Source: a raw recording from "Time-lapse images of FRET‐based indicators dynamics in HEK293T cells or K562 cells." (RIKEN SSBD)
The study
Clustered protocadherins are cell-surface adhesion proteins involved in neuronal self-recognition. Two separately transfected populations of live HEK293T cells were mixed and imaged 24 h later. Here one expresses mouse γB2 with the FRET donor mTurquoise2 in extracellular domain EC1; the other expresses a chimera (γB2 with EC2-EC3 from γA3) with the acceptor Venus in EC5. Both lack the intracellular domain and have optimized linkers.

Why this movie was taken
It is one of a set of close-ups of single donor-acceptor contacts, made to compare original with optimized linkers and matched with mismatched pairs; this pair differs in EC2-EC3. Top, cyan: donor (405 nm excitation). Bottom, yellow: Venus excited directly at 515 nm, not a FRET channel. Both show the same 27.6 x 7.2 µm field, one confocal plane, 60 frames about 1.04 s apart (0 to 61.2 s). Between frames 10 (9.4 s) and 11 (10.5 s) a 515 nm pulse was aimed at an undrawn 2.8 µm circle, about 33% from the left and 62% from the top of each panel. Donor brightening there would indicate FRET. Lightly smoothed, fixed contrast, no drift or fading correction; the brightest donor pixels saturate.

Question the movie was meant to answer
Does donor brightness in the bleached spot change after the pulse, or not, compared with the rest of the contact?

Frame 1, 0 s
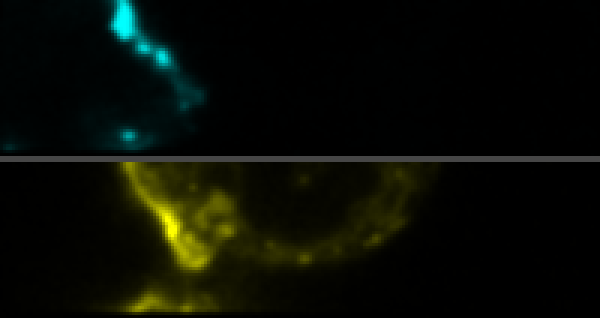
Two HEK293T cells meet here, each displaying one half of a protocadherin FRET pair. In clustered protocadherins generally, EC1-EC4 of molecules on opposing membranes bind antiparallel, EC1 against EC4 and EC2 against EC3, and matching isoforms join strongly (PMC8901172). Such pairing should bring mTurquoise2 in EC1 near Venus in the partner's EC5, allowing energy transfer. Here EC2-EC3, the part that mainly enforces specificity (PMC5001838), are mismatched, so trans binding should be weak or absent. Destroying Venus tests this: donors that were passing energy to it should brighten, whereas unpaired donors should not.

Before the pulse, the γB2 donor cell, on the left, has its protein concentrated in a few bright patches along its border, fading toward the lower tip of the contact. The chimera-bearing cell lines the same border with Venus but is brightest farther down, so the two proteins share the interface without matching in density. That overlap alone does not show binding, since confocal resolution is far coarser than FRET distances. Venus also fills a mesh and puncta inside its cell, probably secretory or endocytic membranes, around a dark region that is probably the nucleus. A further Venus-bearing edge, probably another chimera cell, runs along the donor cell's lower margin and forms a second, untargeted overlap.

The bleach target covers the lower contact, where Venus is plentiful but donor is sparse. The brightest donor patches lie mostly outside it and can serve as an unbleached comparison, though the saturated ones cannot report further brightening.

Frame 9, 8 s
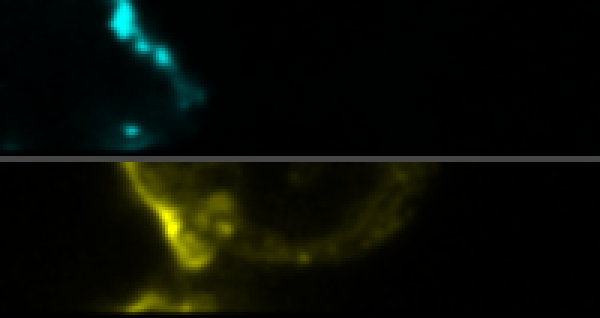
The contact holds steady before the pulse: the γB2 donor patches along the border and the Venus-rich stretch of the chimera cell keep their positions and their unequal distributions over these 8 s. The donor cell's faint lower tip, the part inside the bleach target, shows no sustained rise or fall, so this is a usable baseline. Such stability shows that the protein-rich patches persist, but it does not reveal whether γB2 is bound to the chimera. Clusters held within one membrane would look just as steady.

Inside the chimera cell, membranes are moving. Small Venus puncta shift or drop out of the focal plane and the mesh behind the contact subtly reshapes, probably vesicle traffic and organelle motion. A donor spot away from the contact also creeps about a quarter of a micrometre, perhaps as a vesicle or a small surface cluster. It lies outside the target, so its motion should not be mistaken for a response to bleaching.

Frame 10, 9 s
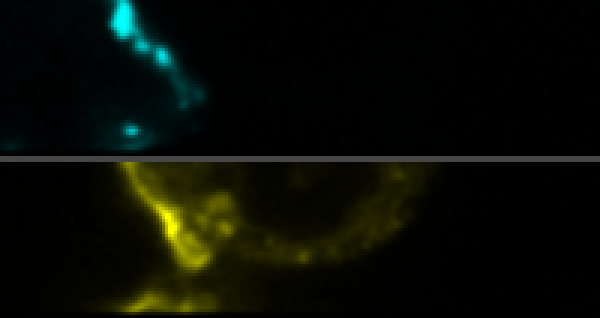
The contact did not visibly change in this last second before the pulse. The γB2 patches and the chimera cell's Venus-rich border hold their places, and the faint donor tip inside the target varies no more than it did between earlier frames. Any lasting donor rise after the pulse can therefore be judged against a flat baseline.

Within the chimera cell, the Venus-bearing mesh still shifts slightly around the probable nucleus, consistent with continuing membrane motion, though one second cannot separate this from noise or small focus changes.

The Venus about to be bleached fills a rounded lobe at the lower end of the contact, not just a thin line. The γB2 tip spreads faintly through roughly three quarters of the same lobe, so the two cells probably meet here in a tilted or folded interface, which gives donor and acceptor a fair chance to lie close together. Some chimera may still sit in compartments just beneath the surface, too far from γB2 to accept its energy. Losing that Venus would not brighten the donor, so a large Venus loss need not produce an equally large donor response, even if some molecules are paired.

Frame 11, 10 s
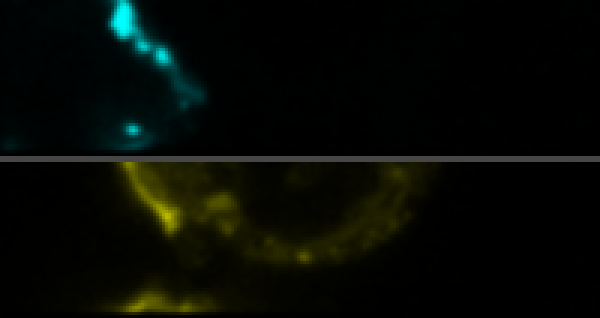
The pulse has destroyed most of the chimera's Venus at the lower contact, yet the γB2 donor facing it shows no clear brightening. The rounded Venus lobe falls to about an eighth of its level within one frame, while the donor tip stays within about 4% of its mean, inside the range of the baseline. The tip is far from saturation, so a substantial rise would show: in two contacts between matched γB2 cells from the same dataset, donor in the bleached spot rose by about a fifth and two fifths within one frame. Few of these mTurquoise2 molecules were therefore probably passing energy to Venus, as expected if mismatched EC2-EC3 weakens trans binding. One frame from a sparse donor region cannot exclude a response of a few percent.

The chimera protein itself is presumably still there, now dark. Venus persists along the upper contact, but its brightest patch, at the edge of the target, loses over 40%, and nearby puncta dim too. The separate Venus-bearing edge below the donor cell also drops by nearly a fifth in the same frame. It shares no membrane with the lobe if it is another cell, so spill-over of the pulse is the likeliest cause. Unbleached chimera has not visibly refilled the lobe yet. The donor patches outside the target also hold nearly steady.

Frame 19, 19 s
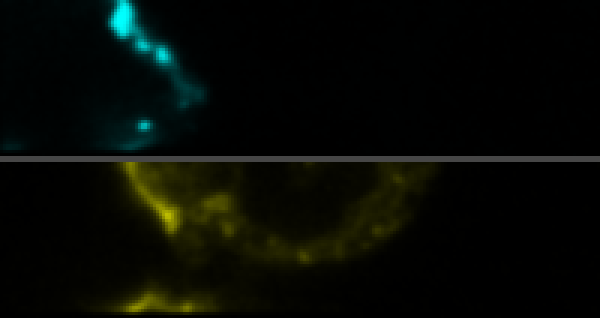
The γB2 donor facing the bleached chimera still has not brightened nine seconds after the pulse, which strengthens the reading that little energy was passing to Venus here. Donor release should be immediate and last as long as Venus stays dark. The lower tip instead keeps its shape and faint level, and the patches outside the target also hold steady. Weak trans binding would explain this, though the sparse donor still leaves room for a small response.

The chimera cell has restored only a trace of Venus to the lobe, at most a faint haze at its upper side. Unbleached chimera therefore exchanges slowly with this region, perhaps because it is held in clusters or enclosed membranes.

The donor spot away from the contact dims by about 16 s, then reappears brighter roughly half a micrometre nearer the tip. It probably is a transported vesicle that changed focus. It remains outside the target, so its brightening is not evidence of FRET.

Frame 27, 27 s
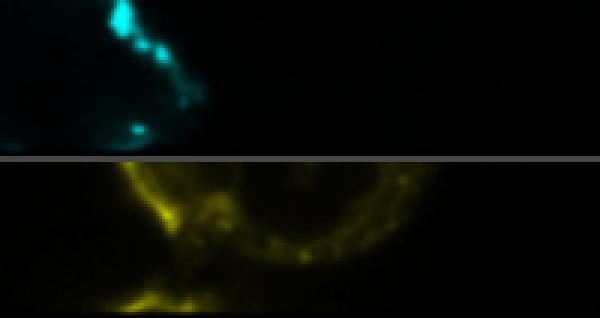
The γB2 donor facing the bleached chimera still shows no rise about 17 s after the pulse. Its tip is, if anything, slightly fainter, while the patches higher on the contact keep their arrangement. Slow photobleaching of mTurquoise2 by repeated imaging could offset a very small gain, but not hide a large one. The evidence still favours little trans pairing here.

The chimera cell has returned only a faint, patchy haze of Venus to the upper part of the lobe, while the bright border just above it stays sharply bounded. Chimera at that border probably moves little over these seconds, so the haze may come from membranes drifting in as much as from diffusion along the surface. Behind the contact, a Venus punctum and a larger patch draw together, probably as organelles shift.

The donor spot reverses course, moving about a third of a micrometre away from the tip, mostly between 20 and 22 s, then nearly pausing by the cell's lower edge. Such a stop-and-go path fits a vesicle better than a fixed surface cluster.

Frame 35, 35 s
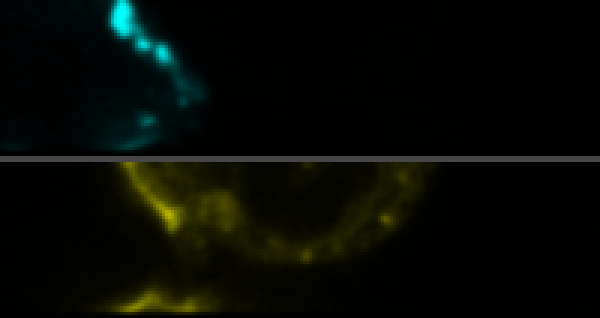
The γB2 donor facing the bleached chimera still shows no rise about 25 s after the pulse: its faint tip keeps its shape but has slowly lost about 5% of its starting level, while the patches above hold their pattern and the unsaturated donor among them is also a few percent down. This slow, shared loss fits photobleaching by imaging or a slight focus change, not an energy-transfer response, which would be a step up. With Venus in the lobe still mostly dark, the absence of a rise again argues against much energy transfer, and so against abundant trans pairing. No late rise suggests slow unmasking either.

The donor spot near the cell's lower edge dims abruptly between 30 and 31 s, stays blurred until 34 s, then sharpens again by 35 s about half a micrometre nearer the tip, though dimmer than before. This second fade and return supports a vesicle moving through the focal plane, although a different vesicle could have appeared.

In the chimera cell, a Venus punctum on the far side of the probable nucleus brightens and shifts a little over half a micrometre along the rim between 32 and 34 s, then nearly stops. Probably it is vesicle transport, which continues while the Venus-rich border stays put.

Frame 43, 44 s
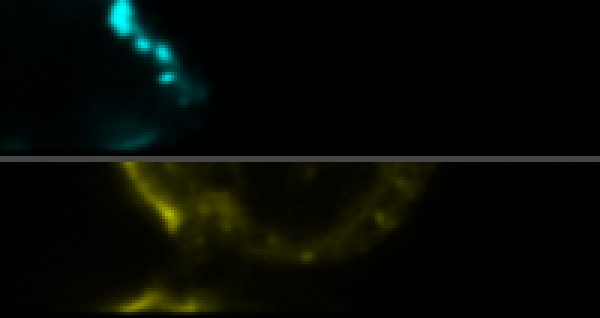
A γB2-bearing carrier in the donor cell is probably riding a motor along a microtubule toward the contact. The donor spot leaves the lower edge, covers about 1.4 µm between 36 and 38 s while brightening sharply, and drifts back slightly by 40 s. It then moves up beside the border and stops short of the lowest bright patch. About 0.7 µm/s, with a pause, fits motor transport of a vesicle far better than surface diffusion. The brightening probably reflects movement into focus, although a second vesicle could have replaced a departing one. The spot stays compact, so there is no sign of fusion with the surface.

This vesicle now lies near the edge of the bleach target and would raise a donor average that included it. That is not FRET: the γB2 tip beside it stays faint, and the chimera's Venus lobe remains mostly dark about 34 s after the pulse. In the chimera cell, the far-side Venus punctum dims and loses its compact shape, probably by moving out of focus.

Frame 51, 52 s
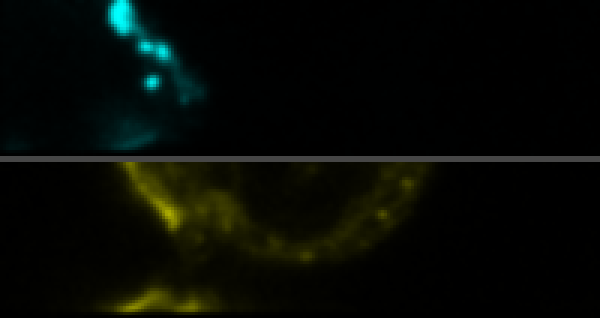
The γB2-bearing vesicle leaves the border without visibly delivering its cargo. It holds beside the contact until 45 s, then retreats about 0.6 µm into the donor cell by 47 s, dimming briefly. It returns toward the lowest bright patches at 49 s and backs away again by 52 s, still compact and bright. These reversals suggest opposing motors or a loose tether rather than docking and fusion, though motion through the focal plane may contribute. Its departure would lower a donor average taken near the target edge, again without any link to FRET.

At the border, the smaller donor patch creeps almost 0.2 µm toward its lower neighbour, which stays put. Some γB2 clusters can therefore probably slide, although a vesicle just beneath the membrane could look similar.

The γB2 tip remains faint about 42 s after the pulse, with the Venus lobe still mostly dark, so the evidence still favours little trans pairing. On the chimera cell's far side, two Venus puncta become distinct, probably vesicles entering focus.

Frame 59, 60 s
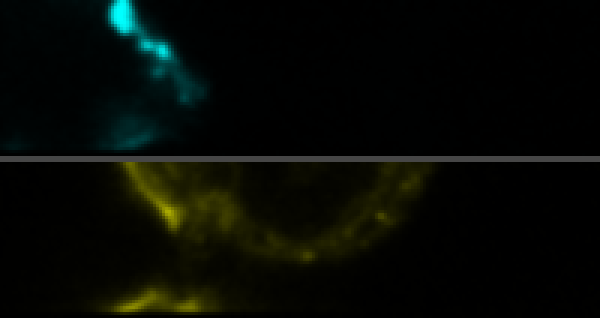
The donor cell's γB2-bearing vesicle probably slips partly out of the focal plane. Its signal falls by about half between 52 and 53 s as it moves about 0.3 µm deeper into the cell. It then reverses, covers roughly 0.8 µm by 56 s, and lingers faint just beneath the lowest bright patch, briefly blending with it at 59 s. Because the dimming began away from the border, and no sudden flash appeared on nearby membrane, delivery by fusion is unlikely. Along the border, the smaller donor patch stops creeping and dims, probably from a slight tilt or loss of focus.

The γB2 tip, which had slipped to about 92% of its starting level by 52 s, climbs back to about that level over several seconds. A donor haze near the cell's lower margin, well outside the target, strengthens over the same seconds, so a slow focus or membrane shift is the likelier cause. Loss of Venus would have released the donor at once, and the chimera's lobe has been dark for some 50 s. The answer visible here is therefore no donor rise tied to the pulse, consistent with little trans pairing by mismatched EC2-EC3. Sparse donor in the target limits sensitivity to a few percent.

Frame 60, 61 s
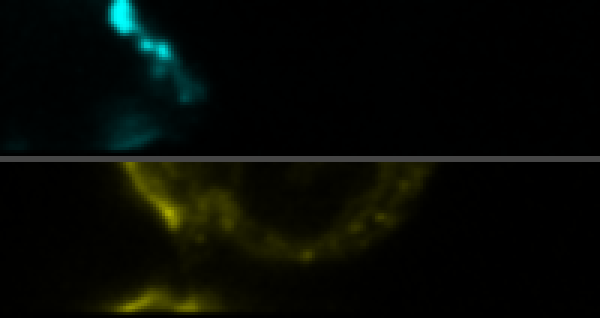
The γB2 donor facing the bleached chimera ends the movie at about its pre-pulse brightness, some 51 s after the pulse. Its tip stays faint and the higher patches keep their pattern, so this last second adds no sign of energy transfer and leaves the reading of little trans pairing unchanged. The smaller donor patch looks slightly crisper again, which fits a focus change better than loss of protein. The vesicle beneath the lowest bright patch remains only a faint smudge.

In the chimera cell, a dim Venus spot persists at the upper part of the bleached lobe, where one has been recognisable since a few seconds after the pulse. Its slightly sharper look now is within frame-to-frame noise. It could be an incompletely bleached compartment or an unbleached vesicle that came in early. The lobe around it holds no more Venus than it did just after the pulse, and the Venus-rich border above still ends sharply and shows little spread into the bleached region.

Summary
Clustered protocadherins signal cell identity by pairing EC1-EC4 across opposing membranes. Pairing here should bring mTurquoise2 on γB2 close to Venus on the chimera, but mismatched EC2-EC3 should weaken it.

From 0 to 9.4 s, the γB2 cell kept a few dense patches along the border and a faint lower tip, while the chimera cell lined the same border with Venus and filled a lobe that largely overlaps that tip. The pulse cut the lobe's Venus to about an eighth by 10.5 s, yet the γB2 tip stayed within its baseline range. It then faded slowly to about 92% by 52 s and returned to its starting level by 60 s, probably through a focus or membrane shift. The lobe regained only a patchy haze, about 17% of its original Venus at most, which then faded again.

Traffic continued in both cells. A γB2-bearing spot, probably a vesicle, moved about 1.4 µm toward the contact between 36 and 38 s, lingered there, repeatedly reversed, then faded from 52 s, probably by leaving focus. The contact as a whole drifted about a quarter of a micrometre, and one border patch crept about 0.2 µm toward its neighbour around 44 to 52 s.

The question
The γB2 donor facing the bleached Venus shows no lasting step after the pulse: it is about 4% above its mean for two frames, within baseline scatter, and back at baseline by 12 s. Unsaturated donor elsewhere on the contact falls by a few percent. The slow recovery after 52 s comes too late and too gradually to be donor release.

The movie argues against a large FRET response, consistent with little trans pairing. Two matched γB2 contacts in the same dataset brightened by about 21% and 40% within one frame, and three other contacts with this mismatched pair changed by 3% or less, or less than that, just after the pulse only if this movie is set aside, so the test can detect binding in other cells. Donor is sparse in this target, so a response of a few percent cannot be excluded, and spill-over dimmed Venus outside it. The vesicle near the target from about 40 s must be excluded from any measurement.

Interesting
1. The chimera's bright border still ends sharply beside the bleached lobe at 61 s, and the lobe holds no more Venus than just after the pulse. Chimera may be held in cis assemblies, or the lobe may be a poorly connected compartment. Imaging fade hides a little recovery, but the lack of refilling is clear; its cause is uncertain. Compare recovery at contacts, free membrane and with a cis-interaction mutant, using a surface label.

2. The γB2 patches persist where Venus is not especially rich. Clustering may not need a trans partner in the chimera cell, although folded membrane or γB2 on an unseen neighbour could explain it. Confidence is moderate. Image isolated donor cells with a membrane dye, in three dimensions.

3. The γB2 vesicle visits the contact and reverses without visible delivery. It could be a recycling endosome or secretory carrier moved by opposing motors. Directed transport is likely, but its identity and continuity are uncertain. Use fast volumes, Rab markers, nocodazole and a pH-sensitive tag for fusion.

